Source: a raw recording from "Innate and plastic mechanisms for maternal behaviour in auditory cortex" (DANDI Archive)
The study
Isolated mouse pups emit ultrasonic distress calls, and virgin females can learn to retrieve them while co-housed with a mother and litter. The authors imaged calcium in excitatory or inhibitory auditory cortex neurons of female mice while playing tones, pup calls and tempo-morphed calls, to ask how much call sensitivity is innate and how experience and oxytocin shape it.

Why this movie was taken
It is one of many recordings following co-housed virgins, tested for retrieval every 12 h and imaged at baseline, first retrieval and later stages. This one is mouse NV54 (C57BL/6) at first retrieval. Prototypical pup calls, those with the most common interval between syllables, were played; the session name lists calls 71b, j6a and 61f. Sound times are not stored. In vivo two-photon imaging, one grey panel: a calcium indicator (type not recorded) in excitatory neurons, brighter as calcium rises with firing. The clip is an excerpt (raw frames 882-1115 of 1220), 232 frames over 59.14 s, about 3.9 per second; 0 s is the clip start. Running mean of 3 frames (0.8 s), slight smoothing, fixed contrast, gamma 0.7; no motion or bleaching correction. Scale not recorded; the view may be rotated or mirrored.

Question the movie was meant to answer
Which excitatory neurons, if any, change in brightness during the pup-call session, when, and how does activity differ between cells?

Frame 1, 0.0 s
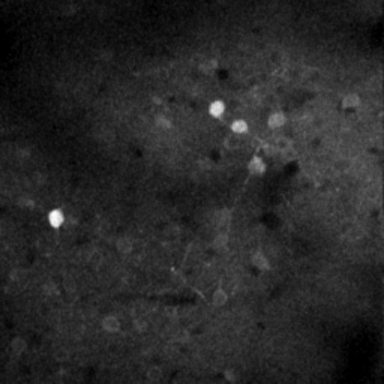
These are excitatory neurons of the auditory cortex in a living virgin female mouse, probably layer 2/3 pyramidal cells, although depth is not recorded. Thalamic and cortical inputs depolarise them, local inhibition limits their firing, and each spike lets calcium in through voltage-gated channels. The indicator binds that calcium and brightens, then fades over hundreds of milliseconds to seconds, so it reports bursts better than single spikes. Elsewhere, excitatory cells in this layer typically fire sparsely. The experiment asks which cells respond to prototypical pup calls at the stage when this female first retrieves, as experience and oxytocin may be reshaping her call sensitivity.

At this moment most cells are dim. Several appear as faint rings, because the indicator fills the cytoplasm and is largely excluded from the nucleus, while surrounding neuropil gives a diffuse glow. Dark round and elongated gaps are probably blood vessels. Three compact somata, two close together and one isolated, are far brighter and evenly filled. They may be firing, but heavy expression with indicator in the nucleus, often a sign of a compromised cell, would look the same. A moderately bright neuron nearby extends thin processes, probably dendrites. One frame gives only a baseline; changes over time must separate activity from expression.

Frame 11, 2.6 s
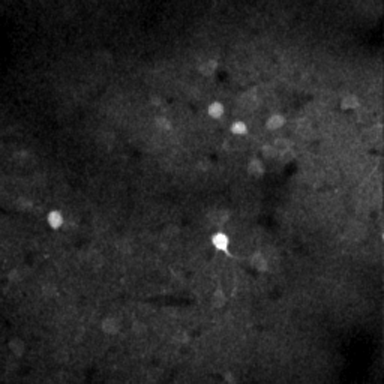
A previously dim neuron fires a strong burst, probably many spikes in quick succession. Barely visible until 0.8 s, it brightens by 1.3 s as a ring around a darker nucleus, then reaches display maximum by 1.8 s as several dendrites light up. Spikes propagating back into the dendrites probably opened calcium channels there, although synaptic input could contribute. By 2.6 s the dendrites have largely faded while the soma stays bright: thin processes clear calcium faster, having more membrane per volume.

The other cells follow different time courses. One of the paired bright neurons and its process peak at 0.5-0.8 s, then decline; its partner and the isolated bright cell fade throughout. Because neighbouring dim somata hold steady, this looks like decay from earlier firing, so their initial brightness was at least partly activity, not just heavy expression. Processes at the field's edge brighten alongside the bursting neuron, hinting at shared input, but without sound times a pup call cannot be assigned.

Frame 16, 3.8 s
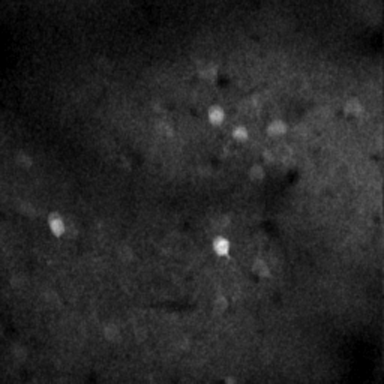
The bursting neuron is clearing its calcium, and no other cell visibly starts a new burst. Its main dendrite shortens and dims between 2.6 and 3.1 s while the soma is still near display maximum; by 3.6-3.8 s the soma has also come down, leaving only a bright core and a stub of process. Pumps and exchangers in the plasma membrane and ER are probably removing calcium, and slow release from the indicator stretches the decline, so firing has likely stopped or become sparse. Of the paired neurons, the one that peaked early keeps fading, while its partner changes little.

From about 3.3 s the cells and vessels shift together and some outlines soften, so the brain itself is moving, probably because the mouse moved. A change in focal depth could add to the later dimming, and the isolated cell's new two-lobed outline is probably motion blur. The dendritic decay began earlier, so it is the safer sign of falling calcium.

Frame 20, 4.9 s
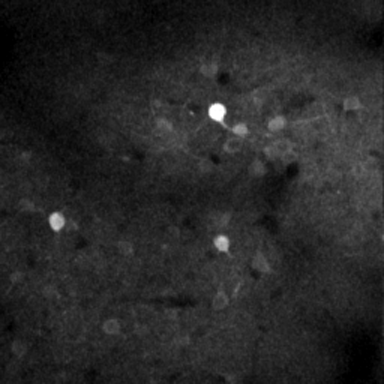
One of the paired neurons, the one that had so far only faded, fires a burst. Its soma changes little until 4.1 s, brightens at 4.4 s and reaches display maximum by 4.9 s, at least two and a half times its trough, as a process running toward its partner lights up from the soma outward. That pattern fits repeated spikes driving calcium entry in the soma and a proximal dendrite. Such a strong rise shows that this bright cell is still excitable, not merely overfilled with indicator.

The partner, which peaked at 0.5-0.8 s, has fallen to less than half that level and stays nearly flat, so even adjacent excitatory cells are active independently here. The neuron that burst at 1.3-1.8 s keeps dimming although the tissue is coming back into focus, which confirms that its calcium is really falling.

Motion has largely settled: other somata regain crisp rings, the isolated cell is single and round again, and fine processes reappear. Those widespread changes are mostly refocusing; the burst far exceeds them. Its trigger, call or spontaneous input, remains unknown.

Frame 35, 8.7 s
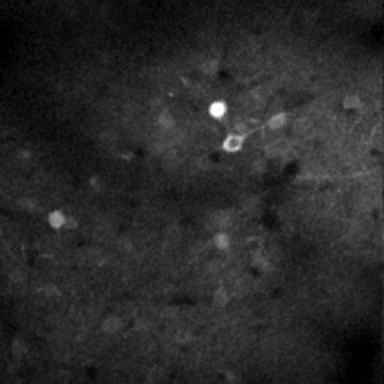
A third neuron, just beside the bright pair, now fires a burst. Its soma is barely visible until 7.4 s, emerges as a ring at 8.2 s and brightens sharply by 8.7 s, as a thin process, probably a dendrite, lights up toward another soma. Their overlap does not establish a synapse. The dark nucleus and fast rise suggest a healthy, sparsely firing cell whose spikes drive calcium into cytoplasm and dendrite.

The brighter paired neuron stays at display maximum, so changes in its firing are hidden, but its process thins from 6.7 s, suggesting that dendritic calcium is clearing. Its partner and the neuron that burst at 1.3-1.8 s keep dimming. The isolated neuron gains modestly to about 5.4 s, above its level before the earlier motion, and then declines, as after a short run of spikes. A small process beside a vessel brightens by 6.1 s and then fades, perhaps a brief local or backpropagated calcium signal.

Tissue moves again at 7.4-8.2 s, so a depth shift may exaggerate the ring cell's rise, but neighbouring somata show no comparable gain. A long process elsewhere brightens over the same half-second, 8.4-8.7 s, so calcium entry is at least as likely as refocusing to have revealed it.

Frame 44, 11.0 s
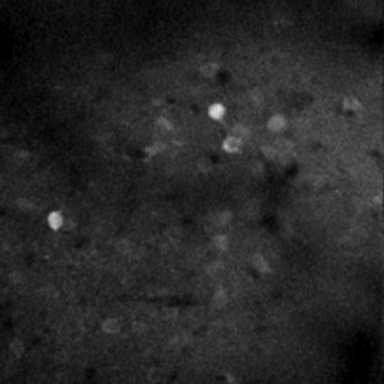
The ring-shaped neuron has ended its burst and is clearing calcium. Its cytoplasm stays bright until about 9.5 s, with the nucleus dark throughout. Its dendrite is faint by 10.2 s and lost by about 10.8 s, while the soma dims steadily to 11.0 s. Calcium extrusion and slow unbinding from the indicator probably set this second-scale decline, with firing stopped or sparse.

The very bright neuron next to it falls below display maximum from about 10 s, revealing a decline hidden earlier. Its short process toward the ring cell persists, so not every process is lost together.

The isolated bright neuron fires again, more weakly than the ring cell: it brightens by about half between 9.2 and 10.0 s, then fades to 11.0 s. Steady neighbours stay equally sharp through this rise, so renewed spiking explains it better than a change of focus. The long process seen at 8.7 s peaks at about 9.0 s and is nearly gone by 10.0 s while focus holds, as expected if it too carried a brief calcium signal. The dim somata that emerge around the ring cell gain little and need not be newly active. Activity therefore remains sparse, with different cells firing a second or two apart.

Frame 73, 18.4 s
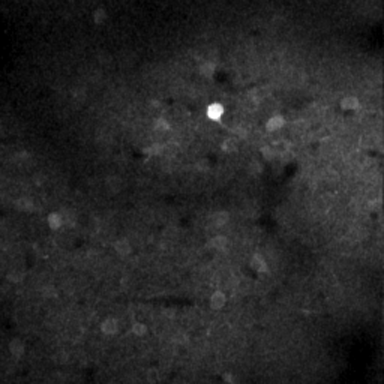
The brighter neuron of the original pair clears most of its excess calcium and then bursts again. Its soma dims steadily to a trough at about 15.4-16.9 s, rises by 17.2 s and reaches display maximum by 17.7-17.9 s, as its process lights up away from the soma, probably a dendrite carrying backpropagated spikes. This renewed burst, with a clear trough before it, shows that much of its brightness is activity, even though its evenly filled nucleus suggests unusual indicator filling.

The ring cell fades almost to the level of dim neighbours by about 15.9 s and stays low. The isolated neuron declines gradually throughout, probably through slow clearance or tapering firing, and does not join the new burst. So activity still alternates between cells rather than synchronising.

A long thin process at the edge of the field flashes about a second earlier: it appears at 16.4 s, peaks at 16.6 s and is lost by about 17.7 s, perhaps a brief dendritic or axonal signal from a cell out of view. Several dim somata sharpen late; weak activity is possible, because the steadier somata do not change focus, but small depth changes cannot be excluded.

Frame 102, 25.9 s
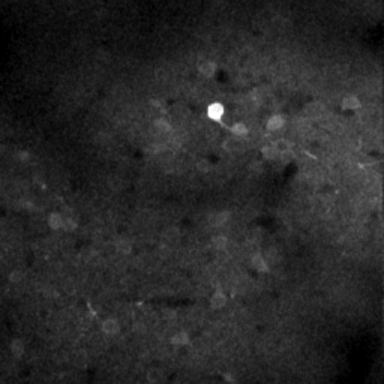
A neuron at the end of the bright cell's process now fires its own burst. It lies where the original pair's partner lay and is taken to be that cell. It is indistinct at 19.7 s but very bright by 21.0 s, as a process on its far side lights up, probably a dendrite invaded by backpropagated spikes. This process is mostly faded by 22.3 s and lost by 23.3 s, while the soma dims slowly to 25.9 s, repeating the faster dendritic clearance seen earlier.

The bright neuron dims through this burst, so the two still fire out of step. It changes little after 22.0 s, then bursts again between 24.6 and 25.9 s, without a matching rise in its neighbour.

Fine processes appear in separate places at 21.0 s and again at 25.9 s, alongside the two bursts. One at 21.0 s, a branched process beside the lower vessel, was also bright at 0.5-0.8 s, when this same partner neuron peaked. Its return while steady somata keep their focus points to calcium rather than depth: shared input, from a call or spontaneous, or a distant branch of the same cell could explain it. Most somata hold steady, so any shared drive recruits few cells.

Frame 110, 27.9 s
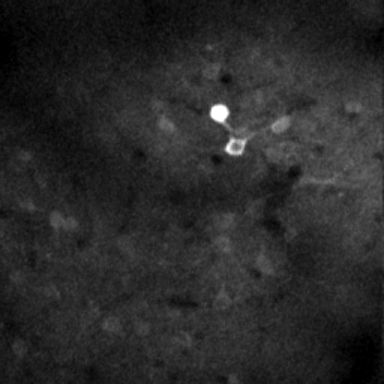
The ring-shaped neuron beside the bright pair appears to burst again. Its outline is faint until 26.6 s, emerges at 26.9-27.1 s and brightens strongly by 27.9 s around a dark nucleus, as the thin process running toward the steady soma on its far side becomes visible. Repeated spikes probably raise calcium in the soma and invade this dendrite, as at 8.7 s. The same cell can therefore recover from quiet and fire again.

The tissue shifts and softens as this rise begins, so the ring cell may also be moving into focus. Its gain, to about four times its quiet level, far exceeds that of other somata, favouring real activity, though depth could exaggerate it. The long process seen at 8.7 s returns with it again. Arousal or a call could link movement and firing, but neither is recorded.

The very bright neuron stays at display maximum, hiding further changes. Its partner dims, from clearance, defocus or both. The isolated neuron is now almost as dim as its neighbours and does not burst, although the small soma touching it brightens slightly by 26.1-26.6 s, before the shift, perhaps through weak firing of its own.

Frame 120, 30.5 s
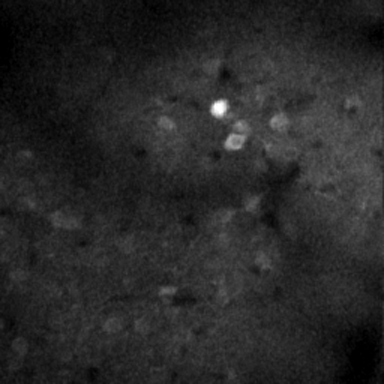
The ring-shaped neuron has ended its burst and is clearing calcium. Its dendrite fades first, faint by 29.2 s and almost lost by about 29.7 s, while the cytoplasm dims more slowly and remains clearly above most somata at 30.5 s. The very bright neuron falls partly below display maximum and its process disappears by 30.0-30.5 s, so it is probably firing less too.

The focal plane has shifted as well, since steady somata lose their usual sharpness through this stretch, and this could exaggerate both declines. The long process fades at its far end while a stretch along the vessel and then a small soma become clear at 29.2-30.0 s. This looks like the plane passing along one neuron's slanted dendrite rather than calcium spreading through it. Calcium may still contribute, because this process has brightened with both of the ring cell's bursts, the first time in tissue that had come back into focus.

The soma between the ring cell and bright neuron, the partner of the pair, brightens between 30.2 and 30.5 s; it may be starting to fire, although refocusing cannot yet be excluded.

Beside a lower vessel, a small elongated structure appears from 29.2 s and persists; activity and focus cannot be separated there.

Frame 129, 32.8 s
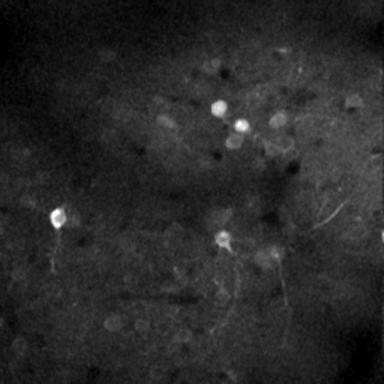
Several excitatory neurons now burst one after another, the busiest stretch so far. The soma between the ring cell and the very bright neuron, the partner of the original pair, rises first, from 30.5-30.7 s to near display maximum by about 31.2-31.7 s, as a process leading away from it becomes visible. A branched process beside the lower vessel brightens with it from 30.7 s, as it did with this neuron's peaks at 0.5-0.8 and 21.0 s. That recurrence makes calcium the likelier cause, from shared input or a branch of the same cell, although the plane is still slightly displaced.

The distant neuron, the isolated bright cell of the opening, follows, rising from 31.7 s to a near-saturated ring around a dimmer nucleus by 32.3-32.8 s, with its dendrite lighting up from 32.0 s. Its adjacent soma stays dim, so focus alone cannot explain this. By 32.8 s the neuron that burst at 1.3-1.8 s fires again with its long dendrite, and a soma beside it starts to brighten too, alongside processes elsewhere. Meanwhile the ring cell and very bright neuron keep dimming.

The staggered onsets suggest a period of raised excitability or successive inputs rather than one synchronous volley; calls remain possible but untimed.

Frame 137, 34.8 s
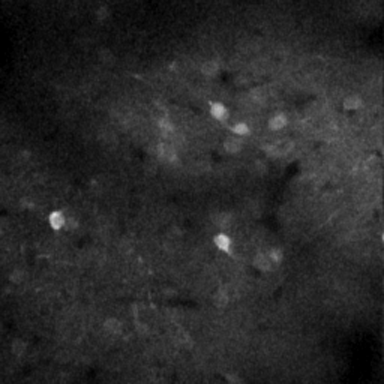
The run of staggered bursts ends with a local group firing nearly together. The neuron that burst at 1.3-1.8 s climbs from a ring at 32.8 s to its peak by 33.3 s, with its long dendrite and a side process bright at the same time at 33.0-33.3 s. The soma near the end of that side process brightens about threefold by 33.3 s with its own long process, and a soma cut off by the field's edge peaks at 33.0 s, as it also did with this neuron at 1.5 s. Shared input to this group is plausible, though a connection is possible.

Branches then clear at different rates: the long dendrite is lost by about 33.8 s, the side process by 34.6 s, perhaps because branches differ in thickness or depth. The soma declines more slowly and is still bright at 34.8 s.

The distant neuron loses its dendrite by about 33.5-33.8 s and dims, while the partner neuron that led the sequence fades steadily; both are probably extruding calcium after firing. A process between it and the very bright neuron appears by 34.6 s as both somata dim and vessel outlines change, so refocusing is likelier than a new burst. As these signals wane, a hazy soma between vessels begins to brighten from 34.6 s.

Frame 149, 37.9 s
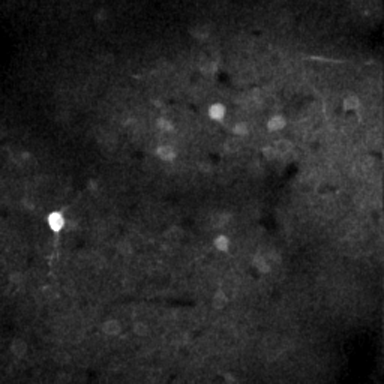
Activity first rises together across much of the field. At 34.8-36.4 s a soma between vessels brightens nearly threefold, several normally dim somata emerge as rings or discs, fine processes light up in separate places, and the surrounding neuropil gains about a tenth before falling back by 37.4 s. Steady somata keep both their brightness and their sharpness, so refocusing explains little of this. A broad wave of synaptic input or an arousal-related change could drive it; a call is possible but untimed. The brightest neurons, including the partner that led the previous sequence and the neuron that peaked at 33.3 s, simply keep dimming, so the episode recruits a different, mostly quiet subset.

The distant neuron then fires a second strong burst about five seconds after its last. Its soma loses calcium until about 36.9 s, begins rising by 37.4 s and saturates by 37.9 s, as thin dendrites light up on one side and a short process on the other. Spikes invading several branches fit this best. The adjacent soma stays dim, again arguing against focus alone.

The very bright neuron rises slightly earlier and more modestly, peaking near 37.4 s, probably after weaker firing. A long process at the field's edge appears from 37.4 s, just as these bursts occur, but shared input remains unproven.

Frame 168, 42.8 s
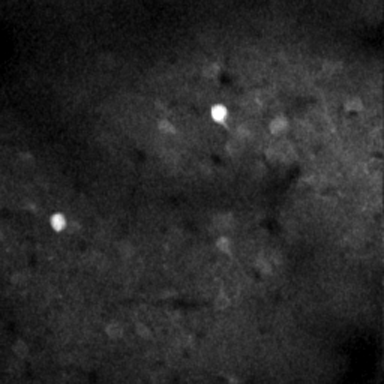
The very bright neuron now fires strongly, overlapping with the distant neuron's response. It is the same cell, by position and by its process toward its partner. It is moderately bright at 37.9 s, climbs by 38.7 s with its rim brighter than its centre, and saturates by 39.4 s as the process lights up. The brighter rim probably means calcium rose in the cytoplasm before the nucleus, so its earlier even filling is weaker evidence for compromise. It stays at or near saturation to 42.8 s, which hides whether firing continues.

The distant neuron's dendrites are clearest at 38.1-38.7 s, suggesting calcium was still entering, then largely gone by about 39.5 s. Its soma remains saturated until about 41.5-42.0 s and only then dips, repeating the faster dendritic clearance.

The neuron that peaked at 33.3 s keeps dimming to its quiet level. The soma between vessels that brightened at 35 s fades smoothly over about five seconds, the time course of calcium clearance rather than of a sudden loss of focus. A brief tissue shift near 40 s softens rings elsewhere and may add to the flicker of edge processes.

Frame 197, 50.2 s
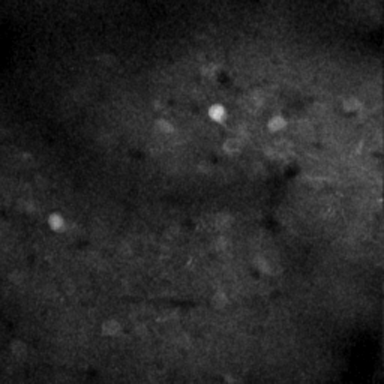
The two strongly active neurons now wind down, probably as firing becomes sparse and calcium is pumped out. The distant neuron briefly recovers to display maximum at 44.0 s, perhaps after a few more spikes, then declines slowly to 50.2 s. The very bright neuron stays near maximum until about 46.6 s before dimming, and its process fades with it.

A small group of other cells fires at 43.0-44.0 s. A peripheral soma triples in brightness by 43.8 s with its thin process and then fades over about four seconds; the neuron that burst at 1.3-1.8 and 33.3 s gains about half and holds it until 45 s; the long process last seen with the ring cell brightens, as do beads on a fine process near the very bright neuron. Steady somata keep their focus, so this is probably real, weak firing with shared input one explanation.

The soma touching the distant neuron then rises modestly at 45.1-46.3 s while its neighbour is falling, so the two can be active separately. At 48.6-48.9 s the ring cell brightens weakly without tissue motion, while fine processes appear farther away, including some seen at 25.9 s. All weaken by 50.2 s. The fall of the two bright somata remains the firmest conclusion.

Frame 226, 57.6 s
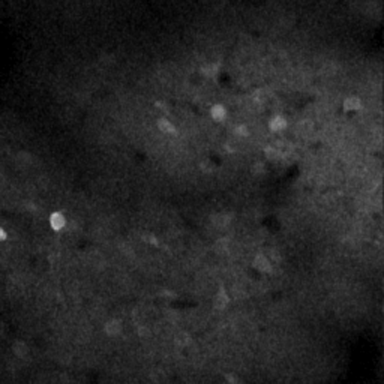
The soma at the end of the very bright neuron's process, the partner that led the earlier sequence, fires a new burst. It is indistinct at 50.2 s and near display maximum by 51.7-52.0 s. A thin process on its far side, probably a dendrite, is visible at 51.5-52.5 s and then fades, as the soma declines to a faint disc by 57.6 s. A second fine process farther off brightens with it, as at 21 and 31 s. The very bright neuron dims throughout, so the two again fire out of step despite the process between them.

At 54.5-55 s the soma that fired beside its neighbour at 33.3 s brightens again, less than twofold, with fine processes nearby. Focus holds steady then, so this is probably weak firing rather than refocusing.

The distant neuron loses calcium until about 53.8 s, changes little, then brightens sharply at 57.6 s with its rim above its centre, as expected if calcium rises first in the cytoplasm. A soma cut off by the field's edge starts about a second earlier, from 56.3 s, and is bright by then. The small tissue shift brings more of it into view but comes after its onset, so these neighbours may share input, though a call cannot be assigned.

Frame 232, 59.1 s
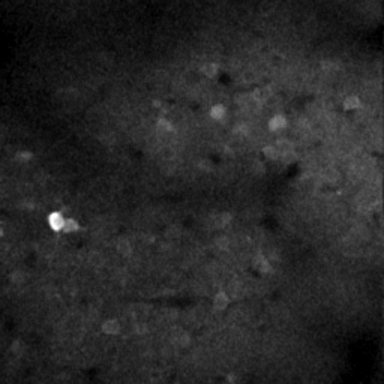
The distant neuron's burst strengthens, and its neighbour joins about half a second later. The first soma saturates by 57.9-58.1 s with its centre still slightly darker, as branching dendrites light up beneath it. They fade from 58.6 s and are mostly lost by 59.1 s while the soma stays bright, so dendritic calcium again clears first.

The adjacent soma, which stayed dim during the distant neuron's bursts at 32 and 37 s, emerges at 58.1 s and peaks near 58.6-58.9 s with a thin process on its far side. That process and the soma's own outline argue against glare from the saturated cell, though a slight focal change could add to the rise. Shared input or a connection between them could explain the lag.

The edge soma dims, partly because tissue shift carries it out of view. The other bright somata change little, so the clip ends with activity still sparse and local: a few excitatory neurons burst repeatedly, usually out of step, and none can be tied to a call.

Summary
Auditory cortex excitatory neurons fire bursts when synaptic drive outweighs inhibition. Calcium enters the soma and dendrites and is then pumped out. Here dendrites repeatedly fade within one to two seconds while somata take several seconds, as expected from their higher membrane-to-volume ratio.

Five neurons dominate. The very bright neuron of the original pair bursts near 4.9, 17.8, 26 and 39 s. Its partner, at the end of its process, peaks at 0.5-0.8 s and bursts near 21.0, 31.7 and 51.8 s. The ring cell beside them peaks near 9 and 28 s, with a weak rise at 48.6 s. A lower neuron bursts at 1.3-2 and 33.3 s, and weakly at 43.5 s. The isolated neuron of 0.0 s, later called the distant neuron, makes small rises at 5.4 and 10.0 s, falls to its neighbour's level by 27.9 s, then bursts near 32.8, 38 and 58 s, with a recovery at 44 s. Its early brightness was therefore largely calcium, not just heavy expression. The busiest stretch is a staggered sequence at 30.7-33.5 s, followed at 35-36.5 s by a broader, weaker rise of quiet somata, processes and neuropil. Tissue motion and focal shifts complicate small changes, mainly at 27-34 s, but not these large ones.

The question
The movie answers this partly. It shows which neurons change and when: five excitatory cells brighten strongly and repeatedly, several others once or weakly, while most visible somata stay nearly steady. Activity differs in timing, strength and recurrence. The very bright neuron and the distant neuron stay active for many seconds, the partner fires shorter bursts, and the ring cell and lower neuron are quiet for long periods between theirs. Bright cells usually fire out of step, with overlap at 30.7-33.5 s, 38-44 s and the end. Saturation hides some peaks. Without sound times, no burst can be called a pup-call response, and one session cannot reveal an effect of experience or oxytocin.

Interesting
1. *The same remote processes light up with one neuron's bursts.* A branched process far from the partner neuron brightens with its peaks at 0.5, 21 and 31 s, and another fine process does so at 21, 31 and 52 s. In another session from this mouse at the same stage, the branched process again brightens with two of this cell's peaks, though not with all. Shared input or long branches of the same cell could explain this. Confidence is high for the recurrence, low for the cause; sparse labelling or volumetric imaging would test it.

2. *The distant neuron's neighbour joins strongly only in its last burst.* It stays dim at 32 and 37 s, rises weakly alone near 26 and 46 s, then brightens about half a second after the 57.6 s onset. In the other session it bursts without the distant neuron, so the pair is not tightly coupled. Paired recording or single-cell stimulation would separate shared input from connection.

3. *Both strong ring-cell bursts coincide with tissue motion* (7.4-8.2 s and from 26.6 s). Shifts recur about every four seconds through much of the clip, however, mostly without a burst, and the weak rise at 48.6 s comes in still tissue. Motion alone is therefore not sufficient. Elsewhere, locomotion on average suppresses auditory cortex activity (PMC10499203). Face video and running records would help.

4. *Two bright cells brighten at the rim before the centre* (38.7 s; 32.3-32.8 and 57.6-58.4 s). Calcium may reach indicator in the nucleus late, although in hippocampal neurons it crosses the nuclear envelope without measurable delay (PMC1950097). Confidence is moderate for the pattern, low for its meaning; a nucleus-targeted indicator would test it.

